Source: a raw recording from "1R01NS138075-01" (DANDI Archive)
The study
The authors image calcium activity of neurons in the anterior cingulate cortex of mice with an Inscopix nVista head-mounted one-photon miniature microscope, and record behaviour, during five days of mirror exposure. They ask which neural circuit mechanisms underlie mirror-induced self-directed behaviour.

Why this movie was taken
It is one of several recordings across mice and sessions, collected to relate neuronal activity to behaviour. This is a freely moving adult C57BL/6J mouse (mouse02, sex not recorded), deposited session 3; which exposure day that is, is not stated. GCaMP6f brightens as calcium rises in active neurons. Left: fluorescence at fixed contrast. Right: the same field after slight smoothing, with diffuse background and each pixel's median in this clip subtracted, so steady signal is removed. The clip covers 59.45 s, starting about 30 min into a 42 min recording, in 171 frames about 0.35 s apart, each averaging 7 raw frames (about 20 per s), which blurs fast events. No motion or bleaching correction, so tissue shifts can mimic signal changes. Scale and orientation are unknown. Behaviour is not shown, and mirror-facing times are not marked. The excerpt was not chosen for its content and may be uneventful.

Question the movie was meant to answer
Does calcium signal change in this field during the minute, and if so where, when and with what spatial pattern?

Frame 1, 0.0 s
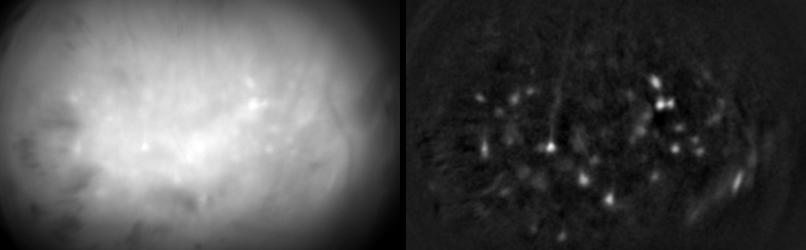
The anterior cingulate cortex is a midline frontal area where excitatory pyramidal neurons, held in check by local interneurons, combine inputs about the body, emotion and other animals. When a neuron fires a burst, voltage-gated channels admit calcium, GCaMP6f binds it and brightens, and the signal fades over roughly a second as calcium is cleared. The study asks whether such activity tracks self-directed behaviour at a mirror; this minute can show only which cells are active and when.

As the clip opens, a sparse subset of neurons sits above its own median calcium level: some twenty compact, soma-sized spots are scattered across the field, including a tight cluster of bright cells, with most of the tissue between them quiet. One active cell has a long, thin process rising from its soma, probably the apical dendrite of a pyramidal neuron lying nearly in the image plane, so calcium appears raised in both. Fainter, broad patches are probably deeper, out-of-focus cells or neuropil. The steady glow in the raw view is pooled fluorescence, and its dark streaks are probably blood vessels absorbing light. The elongated streaks near the curved margin may reflect tissue displacement rather than calcium. A single frame cannot tell whether any cell is rising or decaying.

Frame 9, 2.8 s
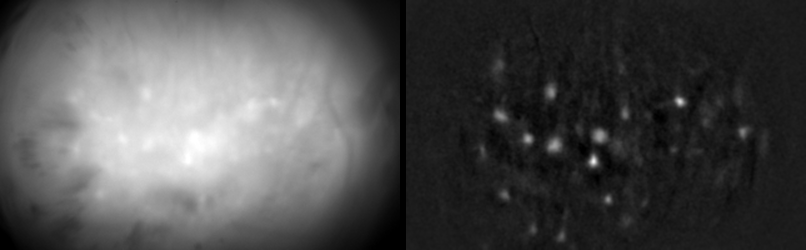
The active set of neurons turns over almost completely within three seconds, with cells firing one after another rather than together. The tight cluster bright at the start fades over about 1.5 s, as does the cell with the long process. A neighbour of the cluster lights up by 0.3 s and dims; a second rises by 1.0 s, peaks near 1.7 s and is fading by 2.4 s. A soma below them then brightens with a thin ascending process, consistent with a pyramidal cell and its apical dendrite, beside a broader, softer body that is probably a deeper cell.

Rises take two to four frames, about a second or less, and decays last longer, as expected for brief bursts followed by calcium clearance. One lower cell stays bright past 1.4 s, perhaps through repeated firing. Peaks are scattered, with no travelling front, suggesting sparse, shifting recruitment. The marginal streaks largely vanish by 2.4 s, supporting tissue displacement as their cause, whereas these somata change individually in place.

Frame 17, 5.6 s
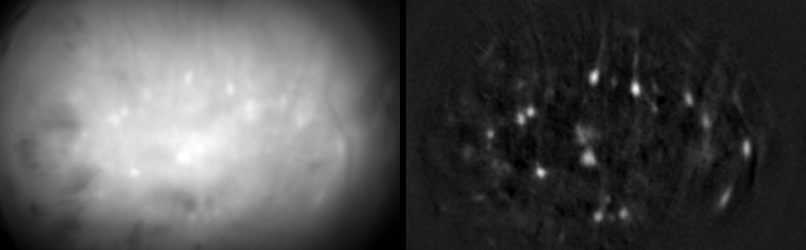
The network passes through a lull and then recruits a largely different set of neurons. From 2.8 to 4.5 s most of the scattered active somata fade together, each over about a second, as expected when firing stops and calcium is cleared. The lower soma of the central group fades most slowly, suggesting stronger or continued firing.

By 5.2 s new cells are rising, and by 5.6 s about a dozen or more are bright, including two upper somata with parallel thin processes, probably pyramidal cells with apical dendrites. Two adjacent cells start a frame or so apart. This recruitment is more clustered in time than the earlier turnover, hinting at shared input, yet the cells are dispersed and no front links them. A broader soma brightens almost where the slow one faded. Its centre lies about half a soma away, many times farther than the tissue moved, so it is probably an overlapping neighbour. The diffuse patch above it is probably out-of-focus cells.

Paired bright and dark marginal streaks return from 3.8 s, suggesting tissue movement, so a focus shift may contribute to some changes.

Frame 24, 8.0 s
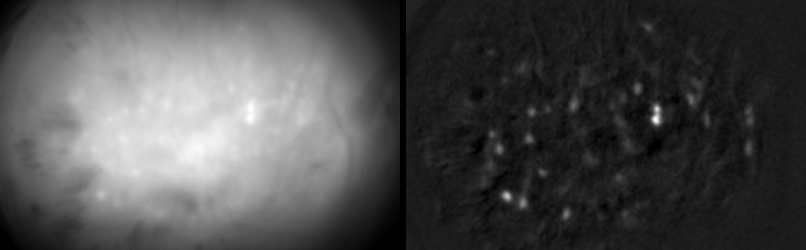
The recruited group peaks at about 5.9 to 6.3 s, then winds down while a few other neurons take over. Most of its somata dim together over the next second or so, consistent with firing ending and calcium being cleared. Timing still differs between cells: of the two adjacent somata, one fades by 6.3 s while its partner remains clear at 7.0 s. The diffuse patch above the broad soma condenses into one rounded body because one side of it fades steadily while the other climbs to a peak near 6.3 s. Those separate time courses suggest at least two overlapping, probably deeper cells, one of which outlasts the other.

Two cells beside an upper soma appear by 7.0 s and soon fade. A tight pair then rises from 7.3 s: the lower cell flares by 7.7 s and the upper is stronger by 8.0 s, perhaps through shared input, though overlapping light could mimic some coupling. A distant cell, rising by 7.0 s, is joined by a neighbour at 8.0 s. Activity thus becomes local and sparse again, without a travelling front.

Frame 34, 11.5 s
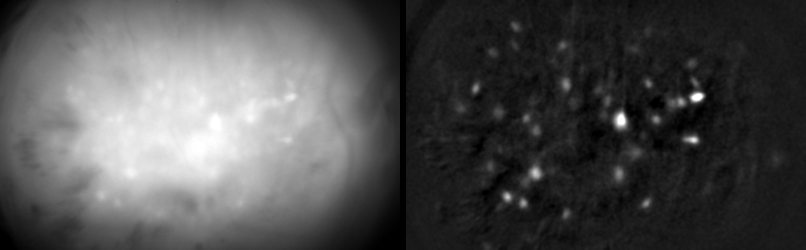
The network moves from a few locally active neurons to broader recruitment, with some cells firing more than one burst. In the tight pair, both cells flare near 8 s and dip together. The upper then keeps fading, while the lower climbs again to a stronger peak near 9.1 s and loses about half its signal in 0.7 s. The second burst in only one partner weakens the idea that shared input alone drives the pair. A soma above them peaks near 9.4 s, then fades.

By 10.5 s several more cells are active, including two adjacent somata. A broad soma, only faintly active earlier, surges by 10.8 s and stays bright at 11.5 s, with a thin process above it, probably a pyramidal cell's apical dendrite. An elongated neighbour brightens too, with a faint oblique process at 10.8 s.

Of two elongated bodies active since about 8.4 s, the lower dims by 10.5 s and flares again from 11.2 s, consistent with a second burst. Dark areas beside bright cells may come from background subtraction, so they need not mean inhibition. Again no front links the cells.

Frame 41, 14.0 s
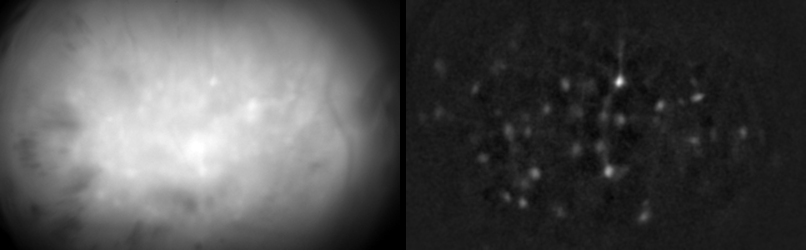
The broad recruitment peaks and then winds down, before two probable pyramidal cells start new transients. The broad soma is already declining after 11.5 s, while an upper soma and a lower cell, both only moderately active then, flare together by 11.9 s. All three fade gradually over the next two seconds, consistent with calcium clearance, perhaps prolonged by residual firing. Two small cells beside the broad soma peak in turn, about a frame apart. Two softer, probably deeper bodies are clear by 12.6 s and then fade.

A different upper soma starts by 13.6 s and is bright with its ascending process at 14.0 s. A lower soma peaks in the same frame, its long thin process also raised, so calcium probably rose in the apical dendrite too. It has a softer neighbour, as did the cell that fired near 2.8 s, but it lies well over a soma's width from that cell, so it is a different neuron. The process's course toward other active cells does not show a connection.

Marginal streaks weaken after 12.2 s, so movement may contribute to the shared dimming.

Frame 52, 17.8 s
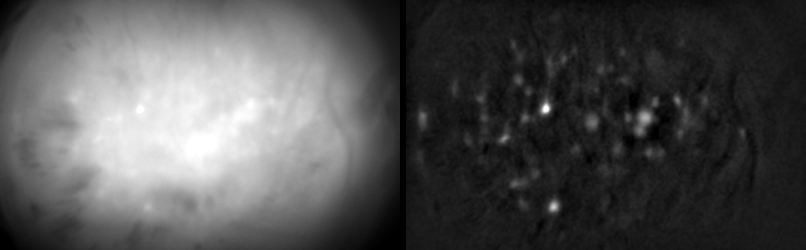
The two probable pyramidal transients prove brief: both somata and their processes dim by 14.7 s, leaving the upper soma to fade over the next second. A distant cell near the margin is strongly active around 15.0 to 15.4 s and decays by 16.8 s. Activity then shifts to a central group of broad, soft-edged bodies, probably deeper neurons. Their calcium rises over two to three frames, much like that of the sharp cells nearby, so their softness reflects depth rather than slower dynamics.

A diffuse patch and a soma below it brighten by 15.4 s. That soma peaks near 16.1 s, a separate rounded cell near 16.4 s, a cell emerging from the patch near 16.8 s, and its adjoining neighbour is strongest at 17.8 s as the others decline. This staggered order fits local sequential recruitment, perhaps through shared or recurrent input, but the separate cell breaks any simple front.

One sharp soma fires by 14.7 s, decays over about two seconds, then flares again at 17.8 s with a faint ascending process, good evidence for repeated bursting. A distant soma with a process flares by 17.1 s and quickly fades.

Marginal streaks strengthen around 16.1 to 16.4 s, so movement may alter some apparent brightness, though it cannot easily explain such cell-by-cell timing.

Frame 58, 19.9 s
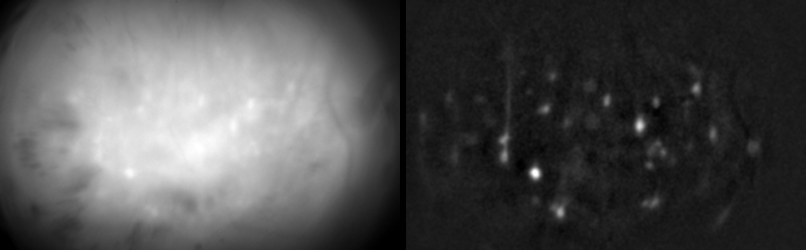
The central group of probably deeper neurons falls silent, and activity passes to scattered, sharper cells firing at different moments. The broad central pair loses most of its signal by 19.2 s. Meanwhile, a lower soma surges from 18.2 s and peaks near 18.9 s, bright enough to show in the raw view. The glow around it has fallen by nearly half by 19.9 s, about the usual pace of decay here, so this was probably one strong burst rather than prolonged firing; the core merely looks steady because it exceeds the display range. A soma with an ascending process peaks near 18.5 s, and another rises only at 19.2 s.

By 19.6 s a compact soma emerges where the lower member of the broad pair faded, and it is bright at 19.9 s. Its sharper outline suggests an overlapping, better-focused neuron rather than renewed firing. A long process brightens at 19.9 s above two stacked somata, probably an apical dendrite, though its owner is unclear.

The paired marginal streaks vanish by 18.2 s, so movement poorly explains these individual rises. Again, no travelling front appears.

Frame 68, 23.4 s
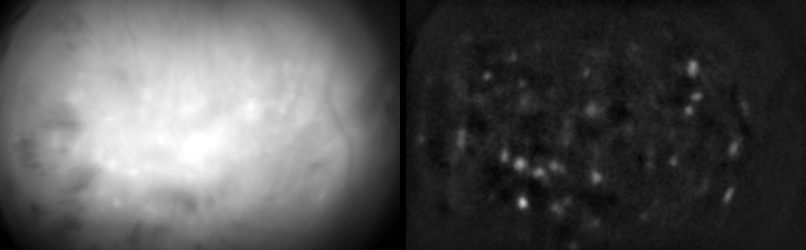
The tissue physically shifts in this interval, and as it settles a local group of neurons emerges active. From 20.6 to 21.7 s paired bright and dark relief spreads across vessels and tissue texture alike, as displacement would produce, perhaps from the mouse moving; synchronous calcium entry would not add dark edges. Apparent starts and stops in this window are therefore uncertain.

The intense soma is dimmer, with a softer neighbour beside it. At 22.0 s, with the relief nearly gone, the long process seen earlier is lit again, now above the lower of the two stacked somata, which is probably its owner. A second, parallel process rises nearby. Both fit apical dendrites of neighbouring pyramidal cells active together. A rounded soma stands out beside an elongated one, probably partly overlapping cells. A compact soma below, faint at 21.7 s, stays bright through 23.4 s with a thin ascending process at 22.7 s, fitting a pyramidal cell. By 23.4 s the upper two decline as further cells brighten alongside, suggesting local staggered recruitment.

Elsewhere, a marginal body flares at 21.7 s, visible even in the raw view, and outlasts the relief, so calcium probably contributes. Distant cells also brighten, so no single front explains the pattern.

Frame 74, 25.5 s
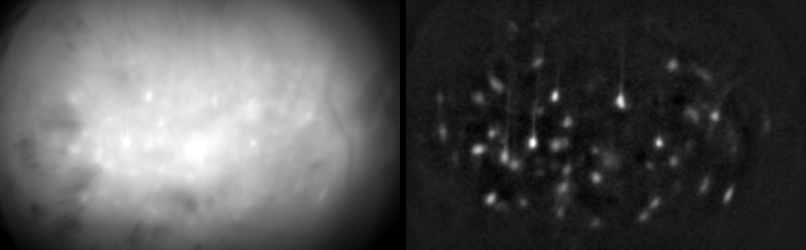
The network enters one of its broadest recruitments so far, with probable pyramidal neurons starting transients in succession rather than as one synchronous volley. The local group active at 23.4 s mostly fades over the next second, while a cell beyond it that was only moderately active flares at 23.8 s. That cell then decays over more than a second, consistent with a strong burst followed by calcium clearance.

An upper soma rises at 24.5 s and peaks at 24.8 s, just as a soma below it begins rising toward its maximum at 25.5 s. A third, farther across, is bright by 25.2 s, and a fourth strengthens at 25.5 s. Their long processes are nearly parallel, supporting apical dendrites sharing one orientation. A broad soma peaks around 24.5 to 24.8 s; as it fades, an adjoining body becomes distinct.

Tissue relief appears at 23.8 s but clears by 24.1 s, so the later starts are mostly calcium. The close timing hints at a shared drive, but the dispersed order shows no front.

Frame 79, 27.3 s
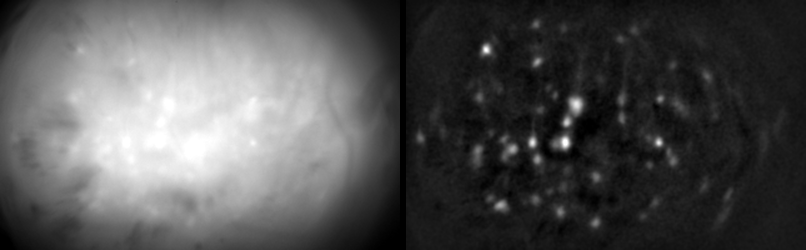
The network stays as broadly active as before, but the cells change and the strongest signal gathers in a central group of neurons whose calcium builds over about a second. The probable pyramidal cells with parallel apical processes mostly fade by 26.6 s, as expected once their bursts end, yet others replace them, so that twenty or more somata are active at each moment, about twice the usual number. One pyramidal cell behaves differently: its soma dims until 26.9 s, then brightens again at 27.3 s as its process reappears, suggesting a second burst.

In the central group, one member of a soft pair rises at 25.9 s and becomes intense by 26.9 s. A broad body above emerges at 26.2 s and keeps brightening, with a faint ascending process from 26.6 s, so it is probably a deeper pyramidal cell. The soma between them dims, then rises from 26.9 s. This near-joint rise hints at shared local input, though overlapping light could inflate it. The dark surround probably reflects background subtraction.

An upper soma also climbs from 26.2 s, while a small side cluster peaks near 26.9 s, so recruitment is not only central. Marginal relief at 26.2 to 26.6 s makes some early dimming uncertain, but the central rise outlasts it.

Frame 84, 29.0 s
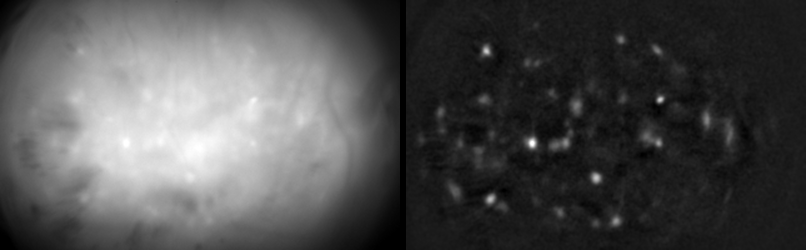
The central group first grows by recruiting neighbours, then quiets as the wider recruitment also ends. At 27.6 s another body joins the chain below the middle soma, and by 28.0 s the left member of the soft pair overtakes its partner. All then fade over about a second, as expected when firing stops and calcium is cleared. Across the field, some twenty-five somata are still active at 28.0 s but only about seventeen at 29.0 s. The staggered rises favour several cells with partly shared input over one spreading glow. The dark surround weakens with the chain, supporting background subtraction as its cause.

Beside it, the probable pyramidal cell that was restarting peaks around 28.0 s. By 28.7 s its process has lost about two thirds of its own peak, while the glow around the soma has lost only a fifth. Thin dendrites probably clear calcium faster, since weaker signal alone would not change these proportions.

Elsewhere, a distant upper cell flares at 27.6 s and a lower soma at 28.0 s; both begin to decline by 28.7 s. Elongated marginal bodies emerge from 28.3 s amid tissue relief, so calcium entry there is uncertain.

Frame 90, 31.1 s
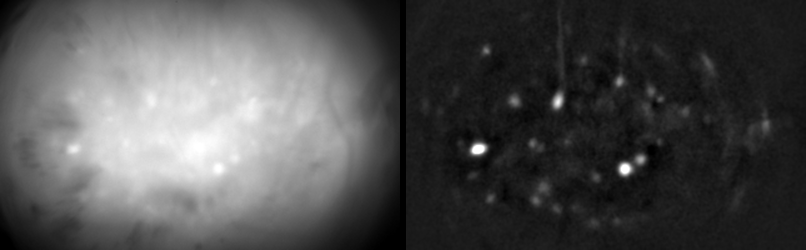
The network trades many weak, fading transients for a few very strong ones. Through 29.7 s most of the active somata dim together, including a compact soma beside the faded central chain that decays over about two seconds, consistent with calcium clearance after firing.

Two distant neurons then become clear at 30.1 s and climb for about a second, until both show even in the raw view. This gradual build-up suggests sustained or repeated firing. Their shared timing could reflect common drive, but one coincidence cannot show it. The lower of these cells first appears with a soft neighbour that stays weak until 31.1 s, so the pair probably comprises separate cells with different firing.

Another soma with a short ascending process peaks near 30.1 s and dims. At 31.1 s a probable pyramidal cell flares within about one frame, its long apical process raised too, while a second soma and process brighten more faintly. Marginal streaks persist, but movement poorly explains these separate rises.

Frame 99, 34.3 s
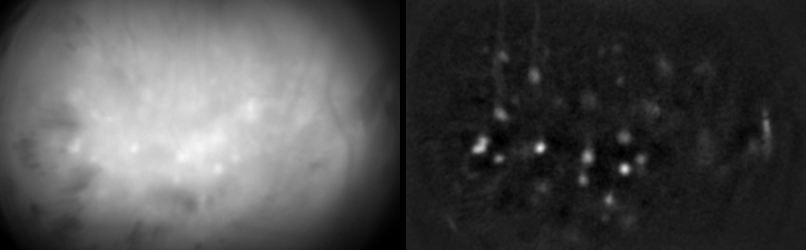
Two neurons hold high calcium for seconds while others around them fire brief, staggered transients. The intense lower soma stays high for about two seconds, with a small renewed rise near 32.9 s, and dims clearly by 33.9 s, supporting the sustained or repeated firing suggested earlier. Its distant counterpart is already weakening by 31.8 s, takes about two seconds to lose half its signal, and becomes two-lobed by 34.3 s, probably as an adjoining cell becomes active.

The probable pyramidal cell that flared at 31.1 s is dim by 32.2 s, its process fading before its soma. The second soma peaks just after it and decays more slowly. A cell near the distant bright one is intense by 32.2 s, then fades. Another appears by 32.5 s, dips, and is brighter from 33.9 s, consistent with a second burst. A broad, probably deeper body peaks around 33.2 s.

Tissue relief at 33.6 s clouds exact onsets, but by 34.3 s it has largely cleared, leaving newly active central somata and two upper cells with parallel, probably apical, processes. Recruitment remains dispersed, without a front.

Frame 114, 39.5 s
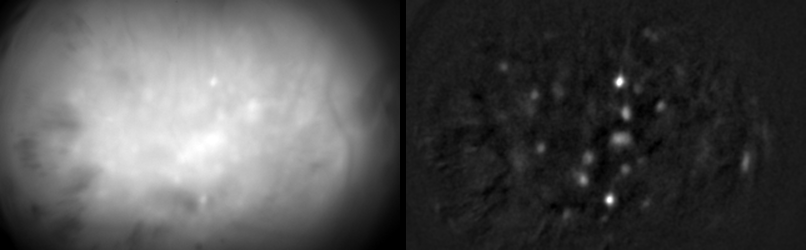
Neurons that were active together around 34.3 to 35.0 s quiet down and then flare again about four seconds later, hinting at a recurring co-active group. The lowest soma restarts first, by 37.8 s, the compact side soma follows at 38.1 s and the soma between the lowest and the upper chain cell by 38.5 s; all are bright at 38.5 to 38.8 s. The upper chain cell joins both times but is less tied to the rest, with its strongest peak alone near 36.7 s. By 39.5 s only the lowest remains intense, so shared input may set the start while each cell's firing sets the duration. One repeat cannot establish an ensemble.

A broad, probably deeper body peaks near 37.4 to 37.8 s, then becomes two-lobed as its neighbour catches up. Two probable pyramidal cells show ascending processes at 37.1 s; a different upper soma begins by 38.5 s and is intense at 39.5 s.

Tissue displacement is largest at 36.0 s, and a smaller shift accompanies each joint flare, so movement or a focus change may contribute. The restarts differ cell by cell, however, and again form no front.

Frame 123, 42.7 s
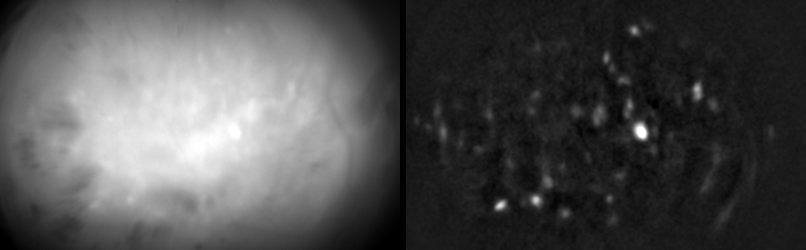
The co-active group winds down cell by cell, and one neuron beside it starts the strongest transient of this interval. The left-hand members of the group are nearly gone by 40.6 s, while the lowest soma decays over about three seconds, as does the broad two-lobed body. This supports the idea that each cell's own firing sets how long its calcium stays up.

A spot barely visible at the edge of that body at 41.3 s is bright by 41.6 s and still climbing at 42.7 s, when it shows plainly in the raw view. Such a climb suggests sustained or repeated firing, and its growing apparent size is probably scattered light around a very bright soma.

Other cells take turns: a stacked pair peaks near 40.6 s, and a probable pyramidal cell peaks with its ascending process around 41.3 to 41.6 s. A distant lower soma builds to about 42.0 s, and its neighbour is stronger by 42.7 s. Marginal streaks persist, but movement poorly explains these separate time courses, and again no front appears.

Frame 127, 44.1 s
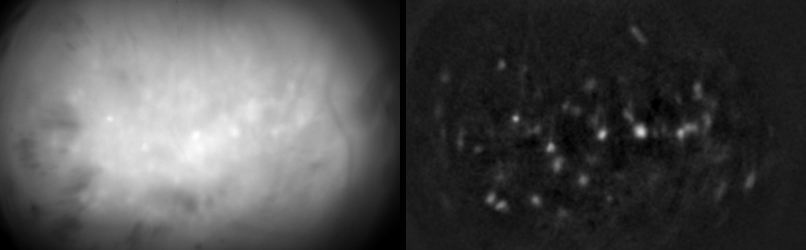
The neuron that fired so strongly winds down while weaker transients start around it, so activity becomes more evenly shared. Its soma holds near maximum to about 43.0 s, then shrinks and dims through 44.1 s, as expected when firing slows and calcium is cleared. The shrinking supports scattered light as the cause of its earlier growth. An oblique extension reaches the soma from 43.0 s and fades alongside it. This may be its own dendrite, but a separate elongated body was already there at 42.7 s, so an overlapping neighbour is equally possible.

A compact neighbour rises from 43.0 s, peaks around 43.4 to 43.7 s and remains active. On the other side, a soma appears at 43.7 s and strengthens with an adjoining elongated body by 44.1 s. A small, distant cell then flares sharply enough to show in the raw view.

Tissue relief at 43.0 to 43.4 s clouds the first onsets, but the later rises follow its fading. They are dispersed, again without a clear front.

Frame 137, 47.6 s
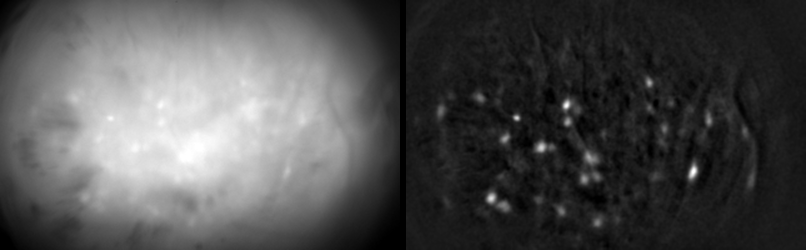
Activity leaves the previously strong neuron and its neighbours, which fade by about 45.8 s, and moves to other local populations that are recruited cell by cell. The small cell that flared at 44.1 s intensifies by 44.8 s beside a softer, probably deeper neighbour. The neighbour has nearly halved by 45.8 s and is almost gone by 46.5 s, while the small cell decays over more than two seconds, so they probably fire separately. A broad body farther out is bright by 44.8 s and dims; a more compact peak at 46.5 s lies slightly to one side, favouring an overlapping cell.

In a nearby cluster, an upper soma brightens by 45.1 s, the lower one by 45.8 s and a softer body by 46.5 s; by 47.6 s the upper soma dominates again. This stagger fits shared local input with different individual firing.

By 47.6 s three of the four neurons that flared together at 34.3 s and 38.5 s, the compact side soma and two central ones, are bright again without the lowest soma. This partial return strengthens the case for a loosely recurring group.

Tissue relief at 47.6 s makes the last onsets uncertain, including the marginal body's flare and the oblique streak below the cluster, which need not be a dendrite. Again no clear front links the cells.

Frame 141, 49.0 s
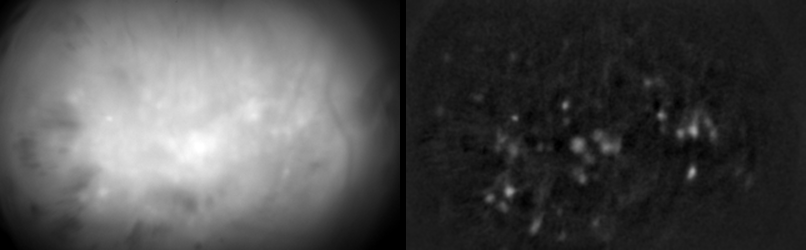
The network hands activity from scattered, sharply focused neurons to two local groups of broader, probably deeper cells. Most of the compact somata active at 47.6 s dim gradually through 49.0 s, consistent with calcium clearance after firing.

In the centre, a broad body emerges at 47.9 s, peaks around 48.3 to 48.6 s, and begins to dim as several soft-edged neighbours brighten beside it at 49.0 s. On the far side, a diffuse patch visible by 48.3 s resolves into several bright cells by 49.0 s. Their close timing hints at shared input, but the gap between the groups gives no evidence of a travelling front.

Near the fading lower pair, a third soma starts at 48.6 s and brightens. An elongated body with a long, faint process also appears, probably a pyramidal cell and its dendrite.

Tissue relief largely clears by 48.6 s, so movement poorly explains the latest rises. The marginal body outlasts it while slowly dimming, suggesting a real calcium transient, whereas the earlier oblique streak disappears, leaving its identity uncertain.

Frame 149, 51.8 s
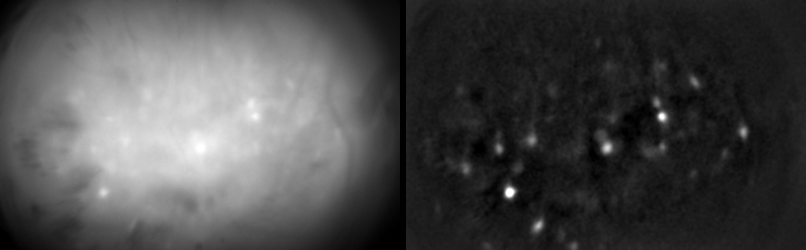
The two softer groups give way to a few neurons with strong, prolonged transients, each on its own schedule. In the central group, the broad body fades by 50.0 s as an adjoining pair takes over. The lower cell makes a small peak near 49.3 s, the upper cell peaks near 50.0 s, and the lower one fires again, more strongly, at 50.7 s and is still bright at 51.8 s. This alternation fits separate neighbours firing in turn, perhaps with shared input. The far-side group mostly fades by 51.4 s.

The third soma beside the old lower pair climbs to about 49.7 s, dips, then rises higher to 51.4 s, so its long transient is at least two bursts. A distant soma bright by 50.0 s also varies while staying high until about 51.4 s; both show in the raw view, suggesting repeated firing. A softer neighbour of the first peaks at about 50.0 to 50.4 s and is faint by 51.4 s, so it fires separately.

A probable pyramidal cell brightens by 50.0 s along its long ascending process. The process is down to half by about 50.7 s and the soma only by about 51.4 s. Another soma with a faint process starts at 51.8 s. Marginal relief is slight, so these are mostly calcium changes, again without a front.

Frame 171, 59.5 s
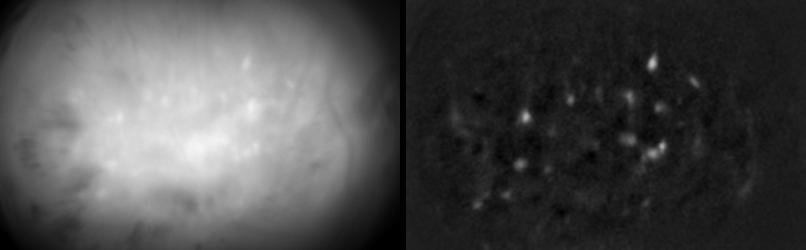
A local row of neurons carries most of the activity to the end of the clip, as the strong transients seen earlier wind down. The intense lower soma fades over about four seconds and the central pair faster, consistent with calcium clearance after firing.

In the row, the end cell stays high from about 53 to 57 s, while the adjoining middle cell peaks three times, near 53.5, 55.3 and 57.7 s, good evidence for repeated bursts beside a sustained neighbour. A third joins by 55.6 s, with a faint ascending process, probably dendritic, and fades first. A separate neuron next to the row flares within two frames to a peak at 56.3 s, lighting one of the longest processes of the minute, so it is probably a pyramidal cell with its apical dendrite raised too. All are weaker at 59.5 s. This fits partly shared input with separate firing. Above them, a probable pyramidal cell peaks near 54.2 s and its elongated neighbour near 55.6 s.

Tissue relief at 58.1 s clouds some changes, but it has cleared by 59.5 s, when an upper soma and a distant one with a process are newly bright.

Over the minute, calcium changes were sparse, staggered and sometimes locally grouped, without a clear front; their relation to mirror behaviour remains unknown.

